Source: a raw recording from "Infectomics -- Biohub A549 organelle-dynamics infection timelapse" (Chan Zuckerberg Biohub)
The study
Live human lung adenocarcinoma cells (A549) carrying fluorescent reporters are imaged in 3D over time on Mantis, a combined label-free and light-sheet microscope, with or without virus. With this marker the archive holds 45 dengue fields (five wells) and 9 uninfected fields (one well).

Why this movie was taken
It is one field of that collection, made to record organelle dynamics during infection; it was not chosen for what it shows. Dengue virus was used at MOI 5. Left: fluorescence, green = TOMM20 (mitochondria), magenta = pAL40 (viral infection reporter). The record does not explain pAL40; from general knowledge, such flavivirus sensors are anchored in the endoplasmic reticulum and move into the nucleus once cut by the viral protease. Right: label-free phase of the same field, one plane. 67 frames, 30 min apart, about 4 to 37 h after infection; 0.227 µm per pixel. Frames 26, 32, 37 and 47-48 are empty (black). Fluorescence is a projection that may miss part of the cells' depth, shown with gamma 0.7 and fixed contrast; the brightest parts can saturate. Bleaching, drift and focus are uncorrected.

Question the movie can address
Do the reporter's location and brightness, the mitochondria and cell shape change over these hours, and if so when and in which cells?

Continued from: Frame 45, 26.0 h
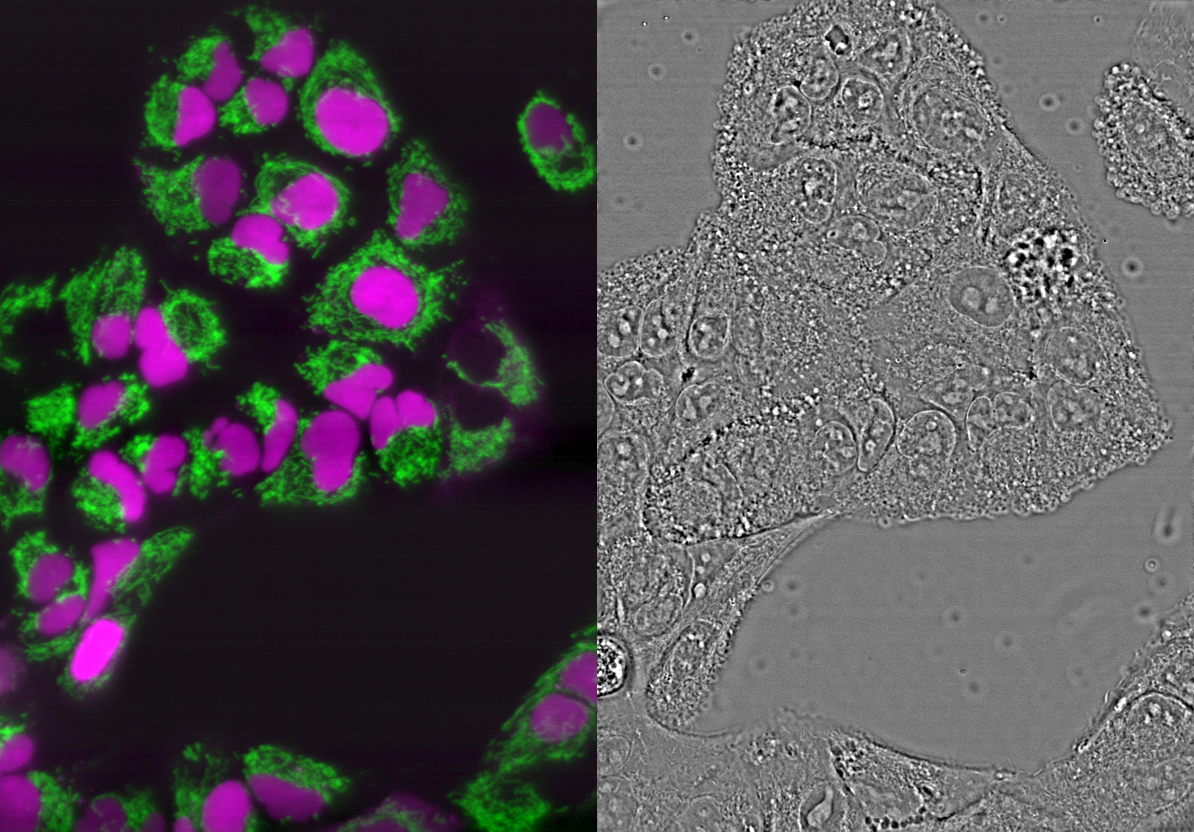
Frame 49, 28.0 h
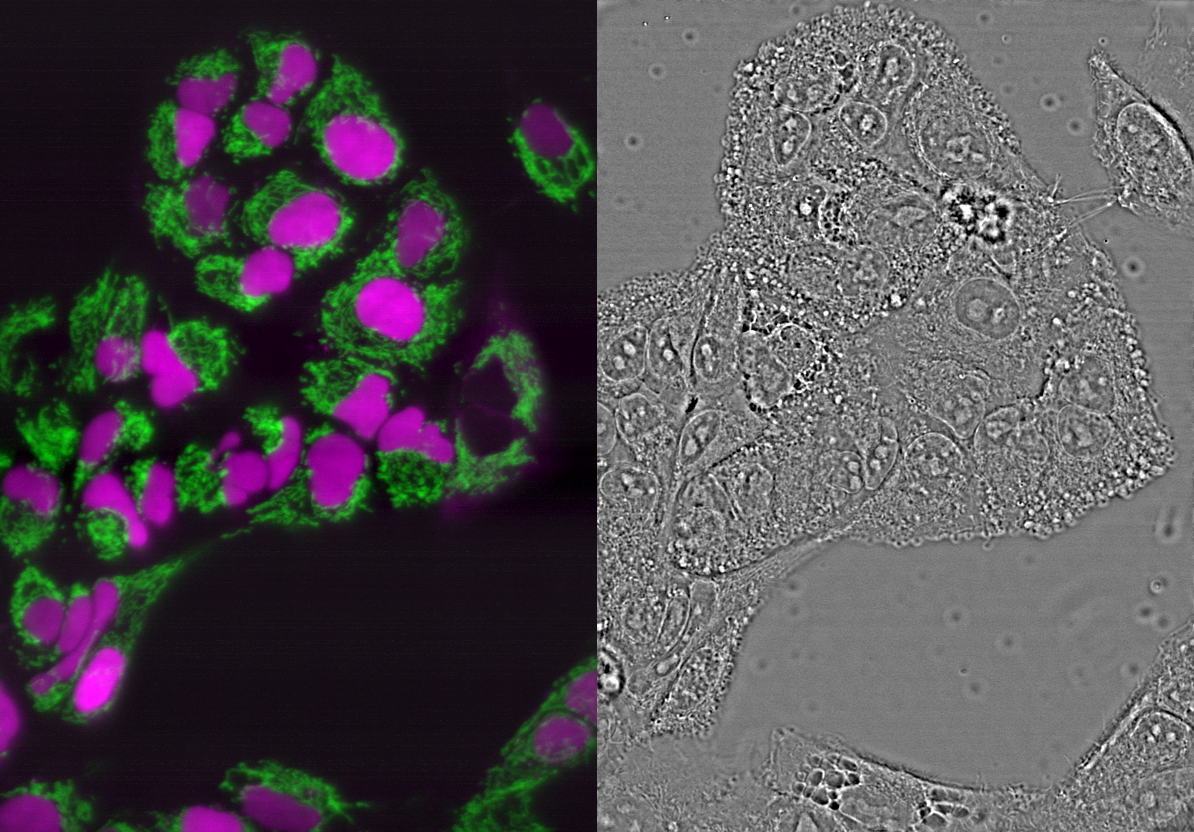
Activated nuclei keep deforming, without lasting loss of pAL40 confinement in surviving cells. The upper notch daughter's nucleus rounds out by 26.5 h, and the figure-eight nucleus in the lower island is a smooth oval by 28.0 h, supporting reversible pressure. In contrast, the small lower-island nucleus keeps its buds throughout, so a weak lamina or post-mitotic defect remains possible there. A lower-left nucleus is stretched into a thin strip between neighbours, probably by crowding.

The phase image now shows dark, scalloped vesicle-like structures outlining the lower notch daughter, the cell with the two-lobed nucleus, and similar ones at other cell borders. Membrane ruffles, blebs or vacuoles could produce them; their cause is unclear. The TOMM20 ring beside that nucleus partly fills in, so its centre was not a fixed compartment.

The second dead cell compacts and is displaced across the island, probably pushed or carried by living neighbours. The isolated cell flattens into a pointed shape, with fine fibres between it and the island. The right-edge nuclei stay dark, and interphase mitochondria remain threadlike.

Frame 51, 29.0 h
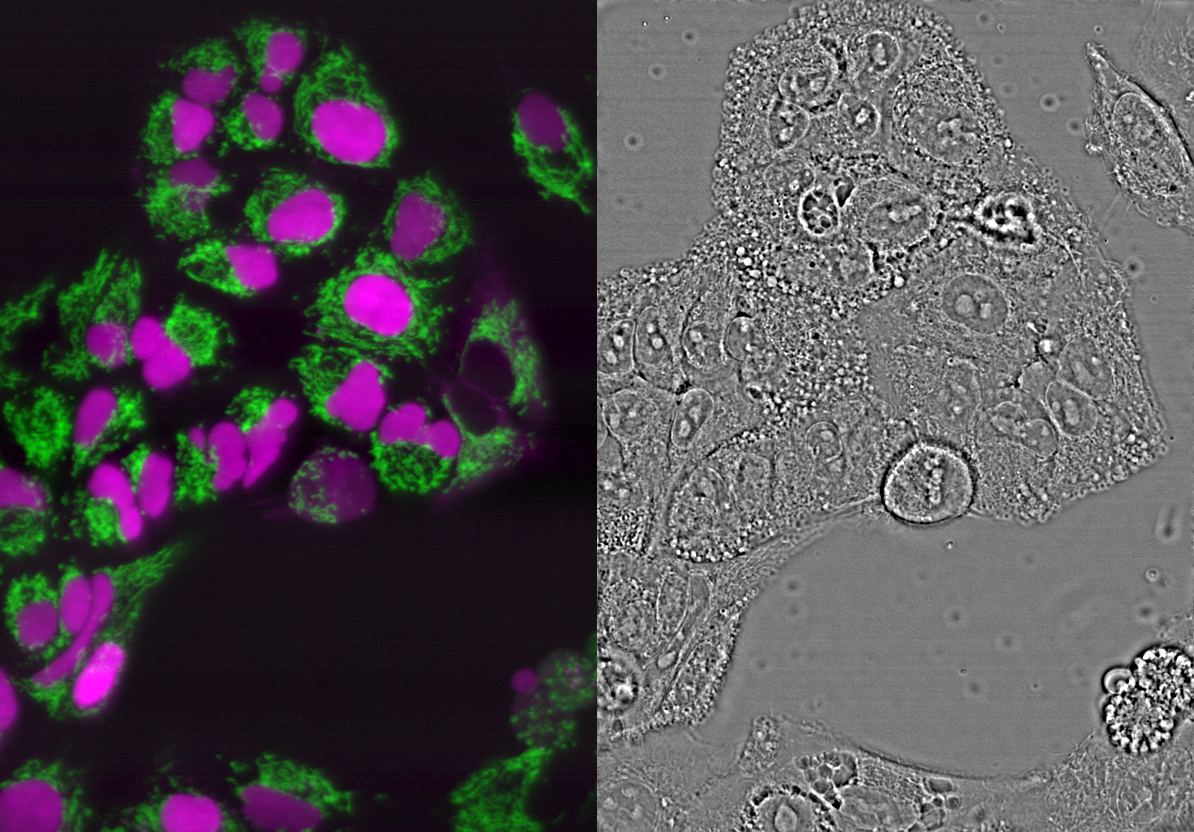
Division and death now occur in the same half-hours, again among pAL40-activated cells. A lower-margin cell of the island had a filled nucleus at 28.0 h. By 28.5 h it is still spread, but its nuclear pAL40 has dimmed as signal appears across the cytoplasm, so the envelope probably opened before rounding finished. By 29.0 h it is a sphere with a central band resembling a metaphase plate, and its TOMM20 is in short fragments to one side. Mitosis therefore remains possible after roughly a day of infection.

At the lower right border, two adjacent cells with moderately pAL40-positive nuclei collapse together: both are spread at 28.0 h and both are bleb clusters by 28.5 h, one still holding a shrunken nuclear patch, the other only scattered TOMM20 fragments. At 29.0 h two abutting granular balls remain, with pAL40 in one bleb, fitting apoptosis. They may be the daughters of the 7.0 h division, because a pair of cells has occupied this spot since. A neighbour with strong TOMM20 and no visible pAL40 survives beside them.

The scalloped structures around the two-lobed nucleus's cell have largely cleared, favouring transient ruffles or vacuoles over lasting damage, while large vacuole-like spaces persist in a bottom-edge cell. Surviving interphase networks stay threadlike.

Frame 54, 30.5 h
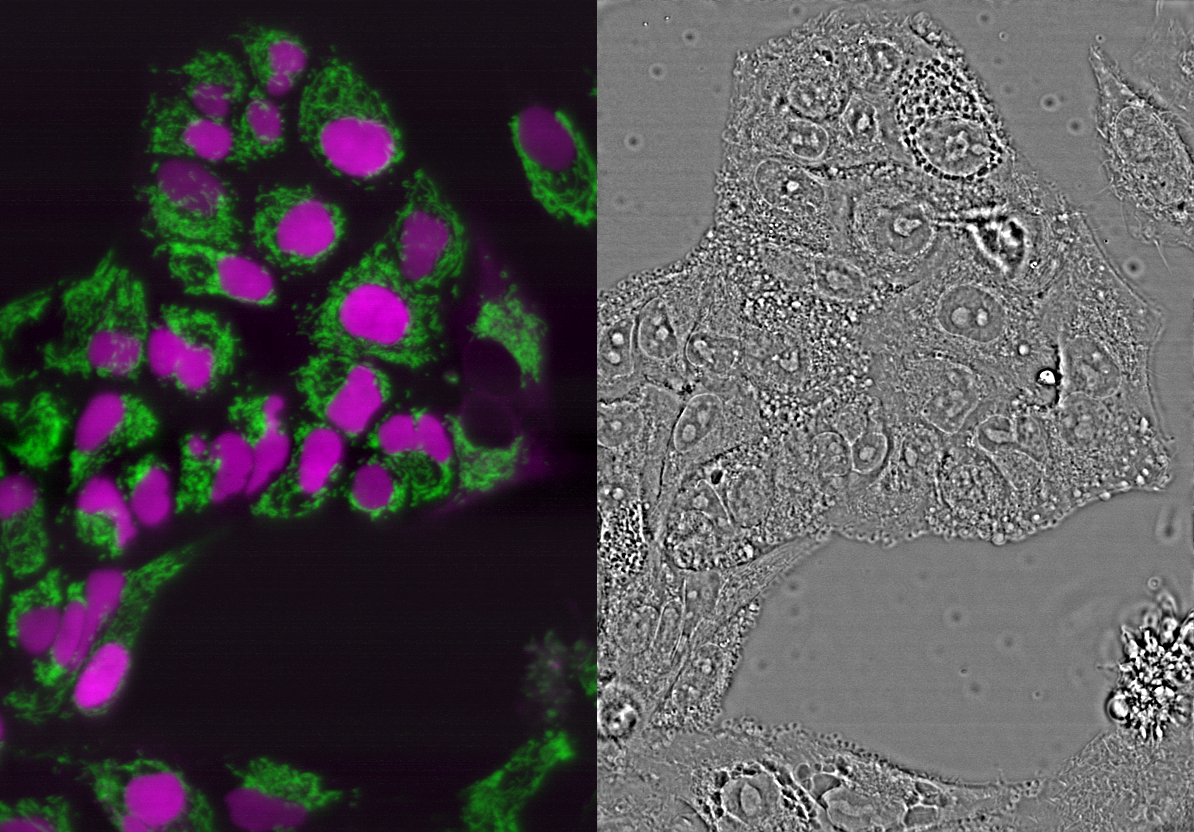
The lower-margin cell completes division and rebuilds both nuclei quickly, so a cell that probably contains viral protease can still finish mitosis after a day of infection. By 29.5 h its two daughters are already flattening, with pAL40 gathering in their nuclei but some still in the cytoplasm. By 30.0 h the signal is almost entirely nuclear and their TOMM20 fragments have become more extended networks. The right daughter stays smaller and dimmer, so division may have been unequal.

Vacuolation is spreading through activated cells. In the upper right cell, dark vesicle-like structures appear around the nucleus by 29.5 h and persist to 30.5 h, and a cell at the left border with a pAL40-filled nucleus is packed with similar ones. They look like low-density vacuoles, perhaps swollen endosomes, lysosomes or ER, though neither their membrane nor a viral cause is identified. The pAL40-filled nuclei and remaining mitochondrial networks argue against imminent collapse. The round vacuole-like structure near the upper central cell disappears by 30.0 h, so some are transient.

The dead cells at the lower right become a spiky mass and lose their remaining pAL40 and most TOMM20, as late apoptosis would predict. Right-edge nuclei stay dark.

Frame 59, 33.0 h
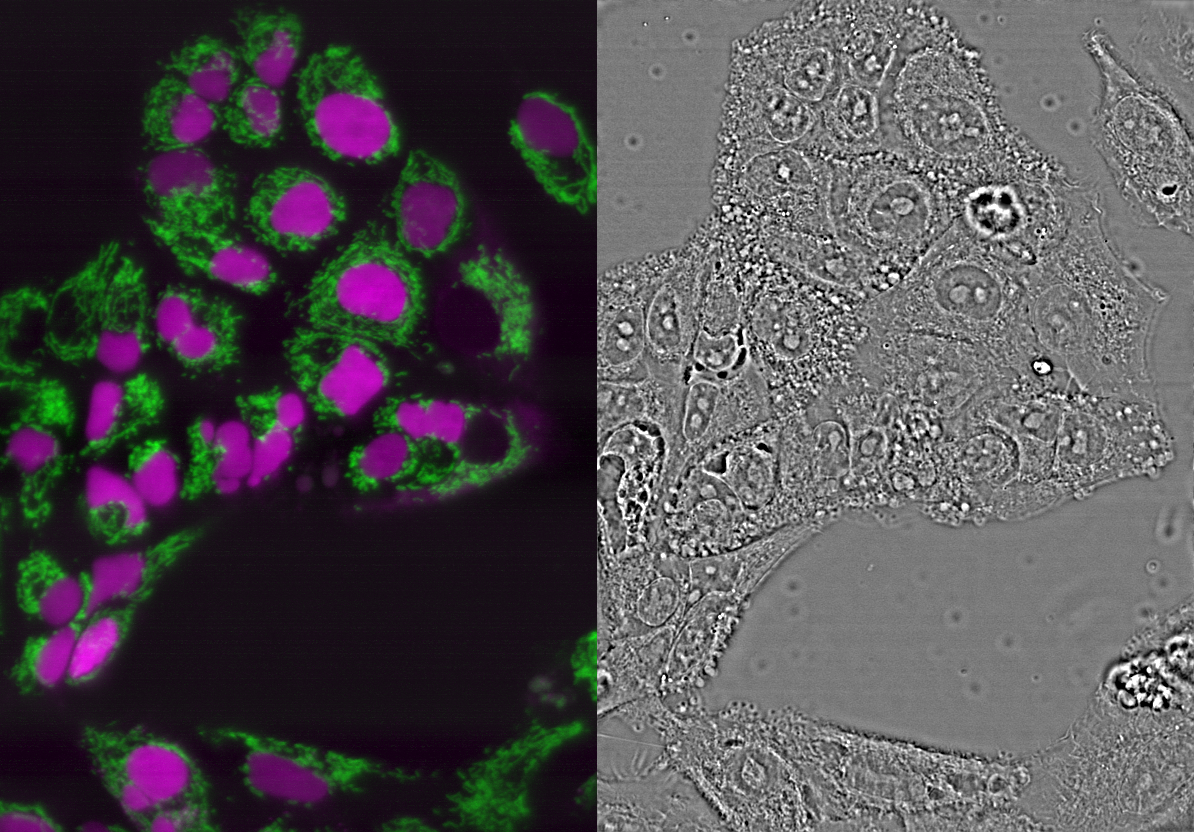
A further pAL40-activated cell appears to die, and quickly. The cell at the island's lower margin, probably the brighter daughter of the 29 h division, is still spread at 32.0 h with a filled nucleus and mitochondrial network. By 32.5 h its pAL40 has shrunk to a small irregular patch with a faint haze, and its TOMM20 is dim and fragmented. By 33.0 h only faint round bodies remain, beside a blebby cluster in phase. This fits apoptosis with reporter leaking out or degrading. Its probable sister still survives, so finishing mitosis does not protect a cell, and the two have not died together.

Vacuoles come and go in some cells and persist in others. In the upper right cell they are present at 31.0 h but largely clear by 31.5-32.0 h, while its nucleus stays filled and its mitochondria threadlike; those in the bottom-edge cell clear too. The vacuolated cell at the left border keeps its vacuoles, and a pAL40-positive neighbour of the left-edge cells develops new ones by 33.0 h. Vacuolation is thus no immediate commitment to death.

In a lower left cell the mitochondria now ring a round, granular zone beside the nucleus, which is bent into a crescent around it. An enlarged juxtanuclear compartment, perhaps virus-remodelled ER, could be pressing on the nucleus, but its membrane is unlabelled. The two-lobed nucleus pinches more deeply yet still confines pAL40. Right-edge nuclei remain dark inside intact mitochondrial networks.

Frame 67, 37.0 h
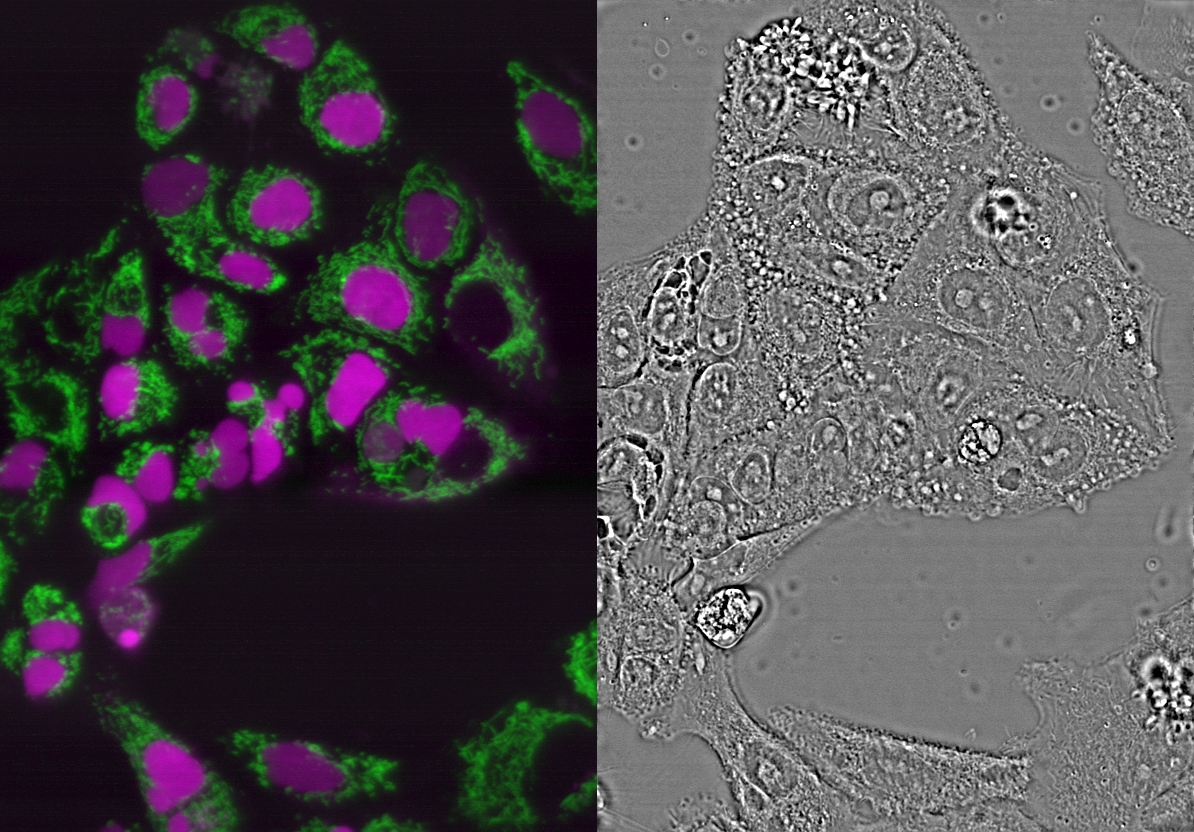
Death now overtakes division: at least four pAL40-activated cells collapse in four hours, and I see no clear mitosis. The bright cell below the island goes first, spread at 33.0 h but a granular sphere by 33.5 h, with sparse TOMM20. From 34.5 h its pAL40 is a faint haze plus one intense spot, perhaps a condensed nuclear fragment. It is the sister of the first cell to die and has outlived it by about 13 h. The surviving sister at the lower margin follows: by 35.0 h its mitochondria are fragmented and its nuclear pAL40 is breaking up, and by 37.0 h it is a granular ball, so that pair begins to die roughly 2.5 h apart. At the island's top, blebbing starts by 35.5 h and two of four clustered cells are faint remnants by 36.5 h. These collapses fit apoptosis, and their clustering late in infection suggests accumulating viral stress, although light dose also accumulates.

One left-edge cell that never showed pAL40 fills with dark vacuoles from 34.5 h, and by 36-37 h its TOMM20 threads have become short and sparse. It resembles the vacuolated activated cells, so it may be infected without enough reporter to show it. Next to it, a pAL40-positive cell loses the vacuoles it had at 33-34 h. Most remaining activated cells, even those with budded or crescent nuclei, keep pAL40 confined and mitochondria extended. Right-edge nuclei remain dark.

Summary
Dengue translates its polyprotein at the ER, where the viral protease helps cut it. If pAL40 is a typical flavivirus sensor (PMC9640912), the same protease frees it to enter the nucleus. At 4 h pAL40 lay at nuclear rims and in cytoplasmic puncta. Nuclear signal began to rise at about 7 h in the lower left pair, was convincing by 8-9.5 h in several cells, and filled most reporter-positive nuclei by 13.5 h. Division ran from 6.5 h to 29 h: in reporter-positive cells pAL40 dispersed at rounding and usually returned to daughter nuclei within an hour, fitting envelope breakdown and re-import. From 17 h activated nuclei became lobed, usually still confining pAL40. Apoptosis-like collapse began at 20.5 h, recurred at 24.5, 28.5 (two cells) and 32.5 h, and clustered after 33 h. Large vacuoles filled several cells from about 25 h, some only for a few hours. TOMM20 stayed threadlike in most interphase cells, fragmenting mainly at mitosis or death, and late in one vacuolated cell. Left-edge and some right-edge nuclei stayed dark, so those cells were uninfected, not activated or unable to report.

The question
Largely yes. pAL40 moves from cytoplasm and rims (4.0 h) to nuclei (7-13.5 h), at different times in different cells, and remains there in survivors at 37.0 h. Two uninfected fields show no such filling: their pAL40 stays at rims and in cytoplasm and only dims, so filling goes with infection. Two dengue fields from other wells repeat it. Mitochondria show no sustained infection-linked change by eye; overall TOMM20 brightness falls by about half or more in infected and uninfected fields alike, which points to bleaching. Cell shape changes through division (6.5-29 h), nuclear lobing (17 h onward), vacuoles and collapse (20.5-37 h). In sampled frames the uninfected fields have isolated deaths but no comparable late clustering and no large vacuoles, and they still contain rounded, apparently dividing cells at 34-37 h. This links late death and vacuoles to infection, but the uninfected fields come from one well, there is no independent viral marker, and the incomplete projection limits fine claims.

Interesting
1. Sensor-positive cells divide, including the brightest lineage (14.5-15 h) and a lower-margin cell at 28.5-29 h, so protease activity does not immediately arrest the cell cycle, and division could pass infection to daughters. I am confident of division, less of the virus in each daughter. No division is seen after 29 h. Test: track lineages with a chromosome marker, stain for viral RNA or NS3, and compare division rates with uninfected fields.

2. Activated nuclei lobe and bud, some within an hour of mitosis, and one becomes a crescent around a granular zone ringed by mitochondria (33-37 h). Pressure from virus-remodelled ER is plausible: related Zika virus gathers cytoskeleton and ER around the nucleus in Huh7 cells (PMC10766649). Lamina weakening, mitotic defects or reporter overload could also contribute. Test: image lamin and ER in infected, protease-inhibited and uninfected cells, including a pre-cleaved reporter.

3. Neither brightness nor ancestry predicts death. A dim right-edge cell died at 24.5 h while brighter cells survived; the brightest sisters died about 13 h apart (20.5 and 33.5 h), another probable pair about 2.5 h apart, and two neighbours that may be sisters died together. A left-edge cell without visible pAL40 also vacuolated at 34.5-37 h, perhaps infected but unable to report. Test: quantify sister death times with a caspase reporter, and stain dark cells for viral RNA.

